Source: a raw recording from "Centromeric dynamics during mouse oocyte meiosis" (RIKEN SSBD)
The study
Confocal time-lapses of SUMO, PIAS ligases, Sgo2 and PP2A at centromeres, and of centromeric cohesion, in mouse oocytes.

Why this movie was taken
It is one of a set of recordings, some with a fusion containing a Rec8 fragment that is cleavable by its name (Rec8f, used here), others with a non-cleavable version (nc), apparently for comparison. The oocyte expresses mEGFP-Rec8f-mCherry-CENP-C, placed at kinetochores. From the design, cutting the fragment should separate mEGFP from mCherry-CENP-C; this is inferred. Left: fluorescence, maximum projection of 5 planes 3.9 µm apart; green mEGFP, magenta mCherry (probable assignment, as the archive's colour key seems copied from another set), overlap white. Right: transmitted light, middle plane only; the record does not identify the bright round object. 270 frames, about 2.01 min apart, 0 to 539.8 min; no printed clock; starting stage not recorded. Field 35 µm, 0.138 µm per pixel. Jumps of the whole field are probably microscope re-centring. Images are smoothed, with fixed contrast per channel; bleaching is uncorrected, and a weak channel can show mostly background. Sparse planes may miss signals.

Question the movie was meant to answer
How do the green and magenta signals at kinetochores compare over time as the oocyte goes through meiosis, and does their ratio change?

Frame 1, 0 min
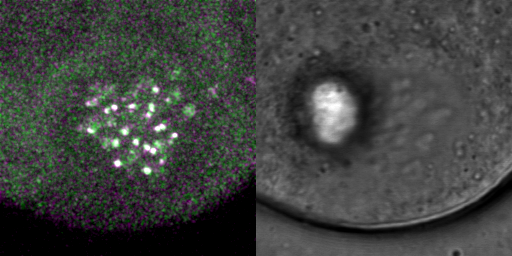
This is a mouse oocyte, which must separate 20 pairs of homologous chromosomes in meiosis I and keep sister chromatids joined until meiosis II. Rec8-containing cohesin provides that linkage. In work on mouse oocytes, separase cuts Rec8 along the arms at anaphase I, while Sgo2 and PP2A keep pericentromeric Rec8 dephosphorylated and so resistant. The reporter places a Rec8 fragment at kinetochores through CENP-C. If separase cuts it, mEGFP should leave while mCherry stays, so a falling mEGFP-to-mCherry ratio would report local cleavage; bleaching could also shift that ratio.

The reporter now looks largely intact: about 30 of the 40 kinetochores expected in meiosis I are distinct, and most carry both fluorophores strongly enough to approach the top of the display. They spread over about 15 by 13 µm as one population. In transmitted light, elongated bodies, probably condensed chromosomes, lie in a smooth, granule-poor zone near the cortex, likely a spindle region that excludes organelles. The oocyte has therefore left prophase arrest and is in late prometaphase or metaphase I: bivalents stretched toward both poles keep homologous kinetochores apart, so a plate seen at a tilt can look scattered. One frame cannot separate these two stages. The bright round body beside the chromosomes is unidentified; it may be an injected oil droplet, but nothing here tests that.

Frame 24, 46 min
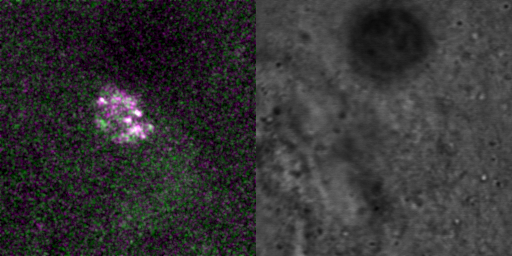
The oocyte goes through anaphase I: its kinetochores are still one population at 14 min, but by 16 min they form two sets, about 15 µm apart at 18 min. This implies that separase has been activated and has cut enough arm Rec8 to release homologs.

A bulge forms on the cortex at 18-20 min, as polar-body extrusion begins. By 22-24 min only one set is in view, forming a ring. The ring then draws together from about 10 to 8 µm across, as chromosomes gather in telophase. Whether this set stays in the oocyte is not shown.

The kinetochores lose mEGFP relative to mCherry. Their ratio, about 1.1-1.3 in display units up to 10 min, is near 1.0 at 12-14 min, just before the sets part, about 0.85 at 16-24 min and about 0.7 by 36-46 min; while two sets are in view, both lean toward mCherry. This is expected if separase severs mEGFP from CENP-C, and fits separase cutting centromeric Rec8 itself in meiosis I (PMC8629431). Cytoplasm far from the chromosomes dips only about 10%, so depth explains little of the fall, and oocytes with the non-cleavable reporter show no such fall through anaphase I. Some mEGFP remains, suggesting incomplete cleavage or some exchange with uncut reporter.

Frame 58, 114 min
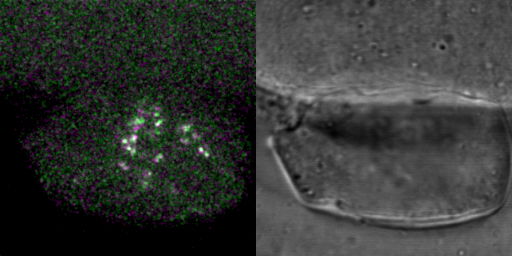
The oocyte seems to be moving from telophase I into meiosis II without interphase. Its kinetochores stay compact to about 68 min, then loosen to span about 12 µm by 92 min, as probably happens when a new spindle forms and captures them. No aligned metaphase II plate is seen.

The set followed to 92 min lies on the oocyte side, settling my earlier doubt. At 102 min two sets are visible, one in the oocyte and one in a smaller, membrane-bounded compartment that is probably the polar body. By 114 min only the latter is in view, so its foci are not the 46 min ones. They spread too.

The mCherry-heavy balance reverses gradually: the oocyte's mEGFP-to-mCherry ratio rises from about 0.7 at 50 min through 0.87 at 60 min and 1.0 at 72-76 min to about 1.1-1.2 by 84-92 min. Between 50 and 70 min kinetochore mEGFP rises while mCherry barely changes, so mCherry bleaching alone cannot explain the start of the recovery. The polar-body set, which had lost mEGFP at anaphase, is back near 1.1 by 102-110 min. Newly made or cytoplasmic uncut reporter probably loads onto CENP-C once separase is inhibited again. Cytoplasm also shifts toward mEGFP, from about 1.06 to 1.26, so depth or bleaching contributes part of the later rise.

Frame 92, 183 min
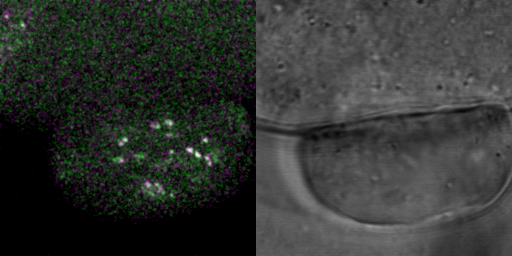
The polar-body chromosomes remain dispersed, with no lasting plate and no clear second anaphase. Their kinetochores spread from about 12 µm at 114 min to roughly 18 µm at 161 min, then regroup into looser clusters spanning about 13 µm at 183 min. Weak or disorganised spindle attachment could explain this drifting. Some foci lie in close pairs, possibly sister kinetochores still held together, but the sparse planes cannot establish this.

The polar body smooths its outline while staying flattened against the oocyte: the granular corner beside the oocyte is gone by 142-148 min, leaving a smooth edge and a distinct cleft. Its cortex is probably settling after cytokinesis, though rotation could contribute.

The oocyte keeps its own set together. Whenever it comes into view between about 120 and 167 min, it is a single group about 8-11 by 5-6 µm inside the nearby cortex, never two sets. It looks looser than a tight plate, so metaphase II alignment cannot be judged, but no second anaphase is evident.

Both sets keep mEGFP at least as strong as mCherry, with ratios of about 1.1-1.3 and no sustained shift to mCherry. Renewed reporter cleavage is therefore not evident, as expected if separase stays inhibited, but dim signals would hide small changes.

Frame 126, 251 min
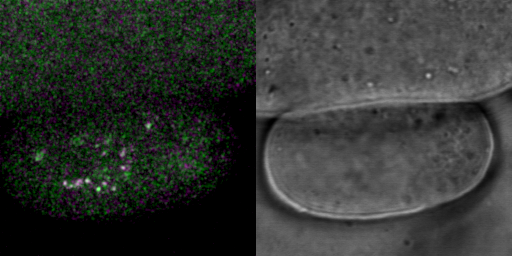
The polar body persists as a separate cell but does not visibly complete a second division. Its kinetochores keep rearranging without settling into a plate: loose clusters from 195 to 217 min give way to strings at 229 and 239 min, the latter about 16 µm long, and then a 7 µm row near the outer cortex at 251 min with other foci scattered away from it. Because these rows change position and orientation between frames, they probably reflect weak microtubule attachment, chromosome drift or rotation of the cell rather than stable alignment. No two sets move steadily apart.

The polar body stays flattened against the oocyte, about 30 by 15 µm. A diffuse, mEGFP-leaning haze recurs at one end, near granules at 251 min. It may be organelle-rich cytoplasm, and does not demonstrate released reporter.

Foci dim and vary individually but show no lasting loss of mEGFP relative to mCherry, giving no evidence of renewed cleavage. The oocyte's own chromosomes are not in view after 185 min, so their state in this interval is unknown.

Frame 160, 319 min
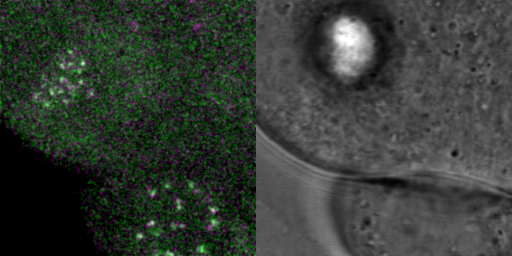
The oocyte has kept its own chromosomes as one compact group, consistent with metaphase II arrest, so their state is no longer unknown. Its kinetochores return at the field edge at 261 min, are largely in view by 271-273 min and, in each later view that includes them, stay a single set a few micrometres inside the cortex. By 319 min about 20 foci form a broad band, roughly 9 by 5 µm, running inward from the nearby cortex. This could be a loose plate on a spindle lying parallel to the cortex, as is usual in mouse eggs, but spindle poles are not resolved. In unfertilised eggs, Emi2 restrains APC/C and so keeps separase inhibited.

The polar-body kinetochores still rearrange among clusters, small rings and a wider arc about 10 µm across, without a lasting plate or second anaphase, suggesting their attachment remains unstable.

Oocyte foci range from mixed or mCherry-leaning at 273 min to balanced or mEGFP-leaning later. Both sets thus retain mEGFP with no sustained loss, giving no evidence of renewed cleavage.

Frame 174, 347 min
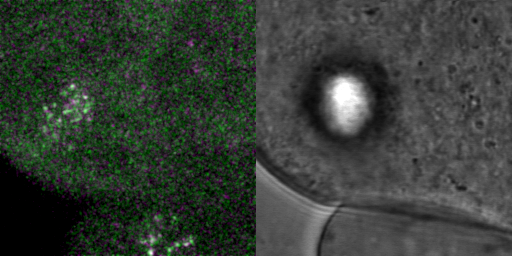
The oocyte appears to remain in metaphase II arrest: its kinetochores stay in one group about 5 µm inside the cortex whenever they are in view, with no split into two sets. The group forms a band about 10 µm long at 329-333 min, then looks shorter and rounder, about 7 µm across, by 347 min. The plate may be tilting with its spindle or chromosomes may be shifting, though sparse depth sampling could also contribute. My loose-plate reading is therefore plausible but less secure.

The polar-body chromosomes keep changing arrangement, from an arc beside the oocyte at 323 min to short rows at 333-337 min. Two rows lie roughly parallel and about 7 µm apart, but they do not steadily separate and the cell shows no furrow at 337 min. Anaphase is therefore not evident; later views cut off part of this set.

Both sets retain mEGFP, with balance fluctuating between foci and frames. No lasting shift toward mCherry suggests renewed separase cleavage.

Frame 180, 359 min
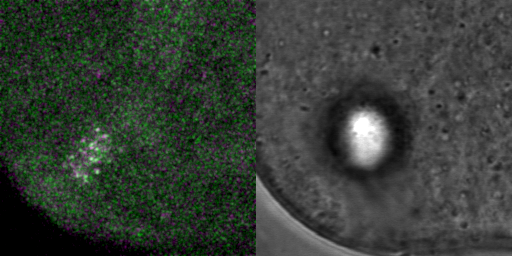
The oocyte remains consistent with metaphase II arrest: its kinetochores stay in one group about 5-7 µm inside the cortex, with no separation into two sets. They move with the cortex as the view shifts, so their displacement is not chromosome movement. The group is loose at 347-355 min, then looks narrower by 359 min, a band about 8 by 4 µm pointing toward the nearby cortex. This modestly restores the loose-plate reading; small tilts of a cortex-parallel spindle could make the same plate alternate between round and elongated in projection. A granule-poor zone extends from beside this band toward the polar body and may include spindle, but its outline and poles are not resolved.

The oocyte foci look more mEGFP-leaning at 347-349 min and more mixed by 359 min, but fluctuate between frames. Clear mEGFP remains, so cleavage is not evident. The polar-body kinetochores are partly visible until 351 min, then leave view, leaving their arrangement unknown.

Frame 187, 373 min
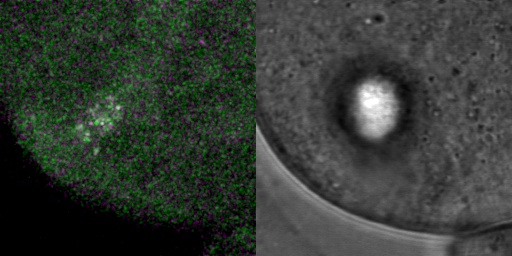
The oocyte still appears to be holding at metaphase II: throughout this interval its kinetochores remain one group, with the outermost foci about 6-7 µm inside the cortex and no separation into two sets. The group looks rounder at 363 min, band-like again at 365 min, and forms a loose band about 7 µm long by 373 min. From 369 min it points more directly toward the nearby cortex than at 359 min. This modestly favours a plate on a cortex-parallel spindle, perhaps tilting slightly, although sparse planes could create some of these shape changes.

The kinetochores keep clear mEGFP, with mixed and mEGFP-leaning foci and no sustained shift toward mCherry. This fits separase remaining inhibited. An isolated mCherry-leaning spot about 10 µm inward recurs in some frames; it could be an aggregate or a stray kinetochore, so it is not evidence of cleavage at the main group.

The polar body remains behind its cleft, but its chromosomes are out of view.

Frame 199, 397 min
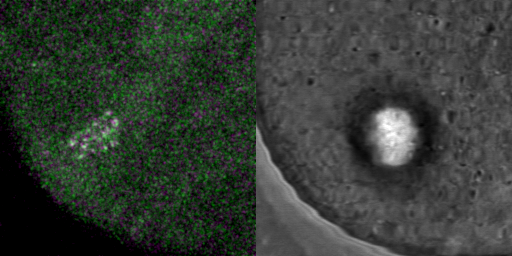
The oocyte still holds at metaphase II, and the evidence for a plate seen side-on is now stronger. Its kinetochores are a loose group at 377 min, then keep a band shape from 381 min. By 397 min the band is about 8-9 by 4 µm, points toward the nearby cortex and ends about 6 µm inside it. At 381 and 393 min granule-poor cytoplasm lies on both sides of this band, as expected if the two halves of a cortex-parallel spindle exclude organelles, although poles remain unresolved and the bright body obscures part of the zone.

At 397 min some foci suggest two closely spaced rows. These could be sister kinetochores facing opposite poles, but the rows do not progressively separate, so this is not anaphase.

mEGFP persists: foci look mEGFP-leaning at 385 min and mixed by 397 min, with no sustained loss suggesting renewed cleavage. The scalloped cortex at 397 min may reflect movement during scanning rather than contraction. The polar body leaves view after 381 min.

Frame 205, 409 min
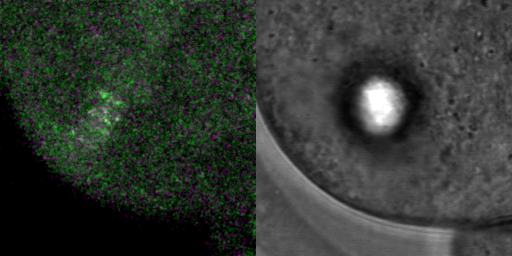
The oocyte still holds at metaphase II: its plate wobbles briefly but does not divide. Its kinetochores form a band about 8-9 µm long at 401-403 min, stand steeper against the nearby cortex at 407 min, then lie at an intermediate angle, still one group, at 409 min. The possible double rows do not move apart, as expected while separase is inhibited. A small turn of the spindle or of the whole cell, or different kinetochores falling into the sparse planes, could explain a tilt this short.

Smooth, granule-poor cytoplasm flanks the band on both sides, clearest at 401-405 and 409 min, while granules gather at its cortical end. This strengthens the reading of a cortex-parallel spindle excluding organelles, although its poles remain unresolved.

Foci lean toward mEGFP at 407-409 min, but with so few dim foci this swing is within the usual frame-to-frame scatter and should not be read as a real gain. Equally, no loss of mEGFP suggests cleavage. Dimmer foci near the cortex at 409 min probably reflect depth.

The cortex is smooth again by 399 min, supporting scan movement at 397 min. A cell edge, probably the polar body, reappears behind its cleft without visible kinetochores.

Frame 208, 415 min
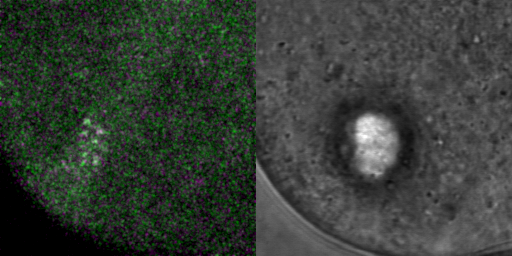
The oocyte still holds at metaphase II: its kinetochores stay in one group and do not divide into separating sets. They form a band about 8 µm long at 411 and 413 min. By 415 min the clearest foci span only about 6 µm, with weaker signal toward the cortex, so the apparent shortening probably reflects some kinetochores lying between the sparse planes, or a slight plate tilt, rather than chromosome gathering.

The granule-poor zone beside the band is smooth at 409 and 413 min but granular at 411 and 415 min. Organelles are unlikely to refill and leave the spindle region so quickly; the middle plane is more likely shifting in depth, as the bright body's changing texture suggests. This fits a spindle-sized zone of limited thickness, but the zone's outline in any single frame is weaker evidence than I implied.

Foci alternate between mixed and mEGFP-leaning, with a few mCherry-leaning at 411 min. Without a sustained loss of mEGFP, renewed separase cleavage is not evident.

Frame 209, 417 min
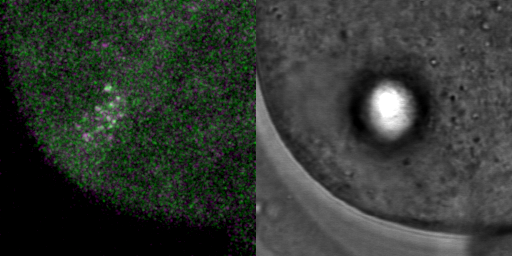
The oocyte still holds at metaphase II, and its plate is seen again as a single band with no separating sets. About 15-20 kinetochore foci extend roughly 7 by 4 µm toward the nearby cortex, ending about 5-6 µm inside it. The foci weak or missing at the cortical end at 415 min are distinct again, which supports the view that they lay between planes or at a poor depth rather than that the chromosomes had gathered.

Smooth cytoplasm returns on both sides of the band, with granules at its cortical end, as at 401-405 min. Its reappearance within 2 min, while the bright body also changes texture, fits a shift in depth past a lasting, organelle-poor spindle zone, not the spindle dissolving and reforming. The poles remain unresolved.

Foci are mixed: mEGFP-leaning at the inner end, with some mCherry-leaning near the cortex. One such frame, with dim signals, does not show separase cleavage. An isolated mCherry-leaning spot about 6 µm inward of the band remains unidentified.

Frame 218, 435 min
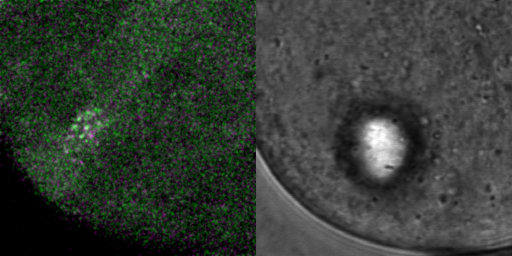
The oocyte still holds at metaphase II: its kinetochores form a single band about 8 by 4 µm, its outer end about 6 µm inside the cortex. The band stands steeper at 429 min, lies flatter at 433 min and is intermediate again by 435 min, so the plate or the whole egg is probably wobbling, not reorienting progressively. Two close rows can be made out at 423 min, as expected if sisters face opposite poles, but they do not move apart afterwards.

Smooth cytoplasm beside the plate at 423-429 min gives way to granules at 421, 433 and 435 min, whenever the bright body looks textured. This repeats the link with focal depth, so the spindle need not have changed.

Foci are mixed at 423 and 429 min, lean toward mEGFP at 425 and 433 min, and are mixed again at 435 min. With no lasting mEGFP loss, renewed separase cleavage is not evident, consistent with continued separase inhibition.

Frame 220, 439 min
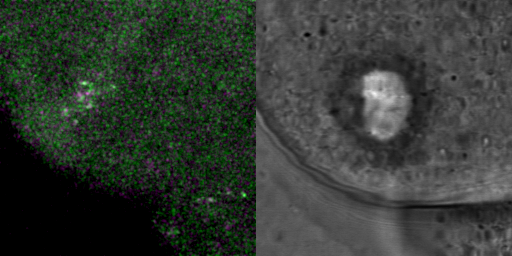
The oocyte still holds at metaphase II: its kinetochores remain one group, with no second set moving away. They form a band about 8-9 µm long at 437 min, but by 439 min fewer foci are distinct, most within about 6 µm, and they end roughly 6 µm inside the cortex. Because the bright body also changes texture, some kinetochores have probably slipped between planes, rather than the plate contracting.

Polar-body chromosomes probably return to view at 439 min, their first clear appearance since 351 min. A short row of kinetochores lies along the border with the oocyte, with a separate cluster about 10 µm away. The row overlies the border, so its assignment is likely but not certain in projection. This scatter fits the earlier unstable attachment; one partial view cannot show anaphase.

Both groups retain mEGFP. Oocyte foci are mixed, with some mCherry-leaning at 439 min, within the usual fluctuation, so renewed separase cleavage is not evident.

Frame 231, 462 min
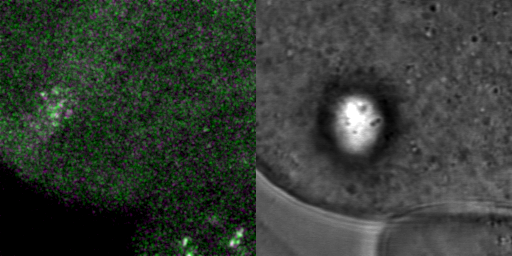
The oocyte still holds at metaphase II, and at 443 min its plate shows two closely spaced rows of kinetochores along a band about 8 µm long. The rows fit sisters facing opposite poles. They do not move apart: the kinetochores look looser at 449 min, form a band again at 454-458 min, and by 462 min span about 6 µm with fainter signal toward the cortex, probably through depth or slight tilt.

The polar body's chromosomes lie clearly inside it from 447 min, supporting the assignment at 439 min. Their kinetochores change from a chain near the oocyte at 443 min to two ring-like clusters at 458 min, with a stray focus outside. The clusters stay about 7 µm apart at 462 min, partly cut off, and no furrow is visible between them at 458 min, so anaphase is possible but not shown; unstable grouping fits better.

Polar-body foci keep strong mEGFP. Oocyte foci include several mCherry-leaning at 458 min but are mixed to mEGFP-leaning again by 462 min, so sustained cleavage is not evident in either cell.

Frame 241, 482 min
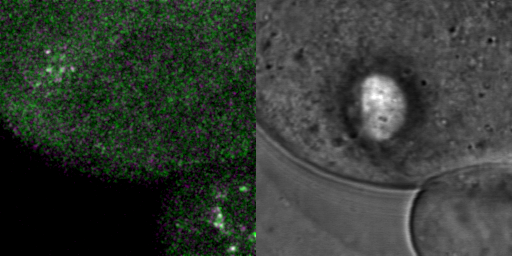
The oocyte still holds at metaphase II: its plate is repeatedly seen side-on, and its sister kinetochores show no sign of parting. The kinetochores form two close rows along a band about 8-9 µm long, clearest at 466 and 476-478 min, and the gap between the rows does not widen. By 482 min only a few foci spanning about 5 µm remain distinct, while the bright body turns textured, so many kinetochores have probably slipped between planes.

The polar-body chromosomes keep regrouping. Their two clusters at 462-466 min loosen into a broken arc by 472 min. Two rows about 4-5 µm apart at 476 min resemble an early anaphase, but by 482 min the foci are a compact cluster with others scattered around it, and no furrow is visible. Unstable attachment or rotation of the set fits better, though part of it lies out of view.

Both sets keep mEGFP. Oocyte foci are mCherry-leaning in places at 468 min, then mixed or mEGFP-leaning by 476-478 min, so renewed separase cleavage is not evident.

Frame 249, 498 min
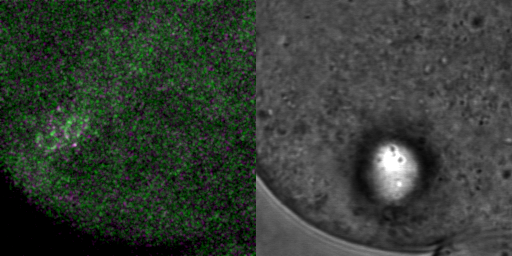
The oocyte still holds at metaphase II. The kinetochores that were indistinct at 482 min reappear as one band about 8 µm long by 484 min, so the plate had not shrunk; they had probably fallen between planes. The band persists, with two close rows suggested at 490-492 min. A few foci lie to either side at 496-498 min, when the band is about 7-8 by 4 µm, but no two sets move apart, so sister separation is not shown. Its outer end stays about 6 µm inside the cortex as the whole egg shifts in the field.

The polar-body chromosomes keep regrouping: bright clusters at 484 min give way to scattered foci at 488 min and a short row at 490 min. Only a few remain visible by 496 min, and none clearly at 498 min, so their later state is unknown.

The oocyte foci fluctuate from mixed at 488 min to mEGFP-leaning at 490-492 min, then mixed to mEGFP-leaning at 498 min with a few mCherry-leaning outliers. Renewed separase cleavage is therefore still not evident.

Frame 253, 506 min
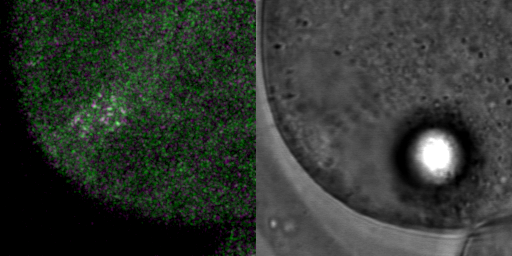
The oocyte still holds at metaphase II: its kinetochores stay in one band about 7-8 by 4 µm, with the outer end about 6 µm inside the cortex and no two sets moving apart. The few foci beside the band at 496-498 min did not become a separating group. The band moves together with the cortex as the view shifts, so it is not migrating within the egg.

Smooth cytoplasm returns on both sides of the band from 500 min, as the bright body loses its texture, again pointing to focal depth. By 506 min a mottled strip between the two smooth areas overlies the kinetochores and may include the condensed chromosomes. This supports a plate seen side-on across a cortex-parallel spindle, although no poles are resolved.

Foci lean toward mEGFP at 500 min and are mixed by 504-506 min. Such brief fluctuation gives no evidence of renewed separase cleavage. The polar body's edge reappears behind its cleft, without distinct kinetochores.

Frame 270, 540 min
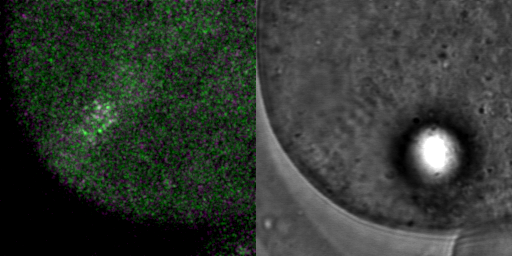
The oocyte ends the recording still apparently arrested at metaphase II, with its sister kinetochores unseparated. The kinetochores remain one group, about 7-8 µm long at 518-528 min and about 6 µm by 540 min, with the outer end still about 6 µm inside the cortex. The shorter span probably reflects tilt or foci lying between planes. Smooth cytoplasm beside the plate is clear at 522 min, granular at 526-534 min and smooth again at 536 min, so the organelle-poor spindle zone has persisted while the focal depth changed.

Foci stay mixed to mEGFP-leaning, with no trend beyond frame-to-frame scatter and no loss of mEGFP suggesting cleavage. The slow lean toward mEGFP over the whole recording is shared by the cytoplasm, so gradual mCherry bleaching is a likely part of it. A faint mEGFP-leaning haze runs inward in line with the plate; it may be organelle-rich cytoplasm, and does not show released reporter. A weak patch in the polar body at 540 min may be kinetochores.

Overall, the only clear mCherry shift accompanied anaphase I and was later reversed. Oocytes with the non-cleavable reporter show no such dip through anaphase I, so cleavage by separase is the best explanation. The return of mEGFP fits renewed separase inhibition with loading of uncut reporter, although where that reporter comes from is not shown.

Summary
In oocytes, separase cuts arm Rec8 at anaphase I to release homologs, while Sgo2-PP2A protects pericentromeric Rec8 so sisters stay joined. The reporter holds a Rec8 fragment at kinetochores, where cutting should free mEGFP and leave mCherry-CENP-C. From 0 to 14 min the kinetochores formed one population carrying both fluorophores, probably metaphase I. By 16 min they had split into two sets, about 15 µm apart at 18 min, and a polar body formed. Their mEGFP-to-mCherry ratio began to fall just before the split, reached its minimum at about 36-50 min, and recovered by 72-92 min, as the kinetochores spread without any interphase being evident. The oocyte set then stayed one group near the cortex in every view, often band-like from 319 min, up to 540 min. This fits metaphase II arrest, in which Emi2 is known to restrain APC/C and so separase, although no spindle poles were resolved. The polar-body chromosomes kept rearranging without a lasting plate or a confirmed second division.

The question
Yes, the ratio changes, once. In background-subtracted display units it is about 1.1-1.3 at 0-10 min, near 1.0 at 12-14 min, 0.85 at 16-24 min and 0.7 at 36-50 min, then 0.87 at 60 min, 1.0 at 72-76 min and 1.1-1.2 by 84-92 min. Cytoplasm dips only about 10% at the minimum, so depth explains little. Two oocytes with the non-cleavable reporter stayed within about 0.9-1.1 through anaphase I, whereas two other cleavable-reporter oocytes fell to about 0.4-0.5 and recovered. The dip therefore reports cleavage, very probably by separase, and the mEGFP left suggests it was incomplete. After 92 min the ratio scatters around 1.0-1.4 with no sustained loss, and sisters do not visibly separate. The slow late lean toward mEGFP is shared by the cytoplasm, and a smaller one appears with the non-cleavable reporter, so it is probably partly bleaching. Display values, early saturation and sparse planes make these ratios approximate, and small late changes could be missed.

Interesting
First, mEGFP recovers within about an hour of anaphase I, in both the oocyte and the polar body. In the oocyte, kinetochore mEGFP rises from 50 to 70 min while mCherry hardly changes, so mCherry bleaching alone does not explain it. Uncut reporter probably loads onto CENP-C once separase is inhibited again; I am fairly confident of loading, less so of whether the reporter is newly made. Blocking translation after anaphase, or photobleaching both fluorophores and measuring their return, would test it.

Second, the ratio starts falling 2-4 min before the sets visibly part, here and in the two cleavable replicates. Separase may need a few minutes to cut enough arm Rec8, but the tethered fragment may be cut faster than cohesin. Imaging every few seconds, with full depth, would test this.

Third, the polar-body kinetochores form arcs, rows, rings and scattered clusters for hours (for example 319 min), while the oocyte keeps one group. The rearrangement is clear; weak microtubule attachment is a guess, and rotation could contribute. Imaging tubulin and DNA with dense planes would separate these. The later dimming of oocyte foci is not special to this reporter: a non-cleavable oocyte dims by about half as well.

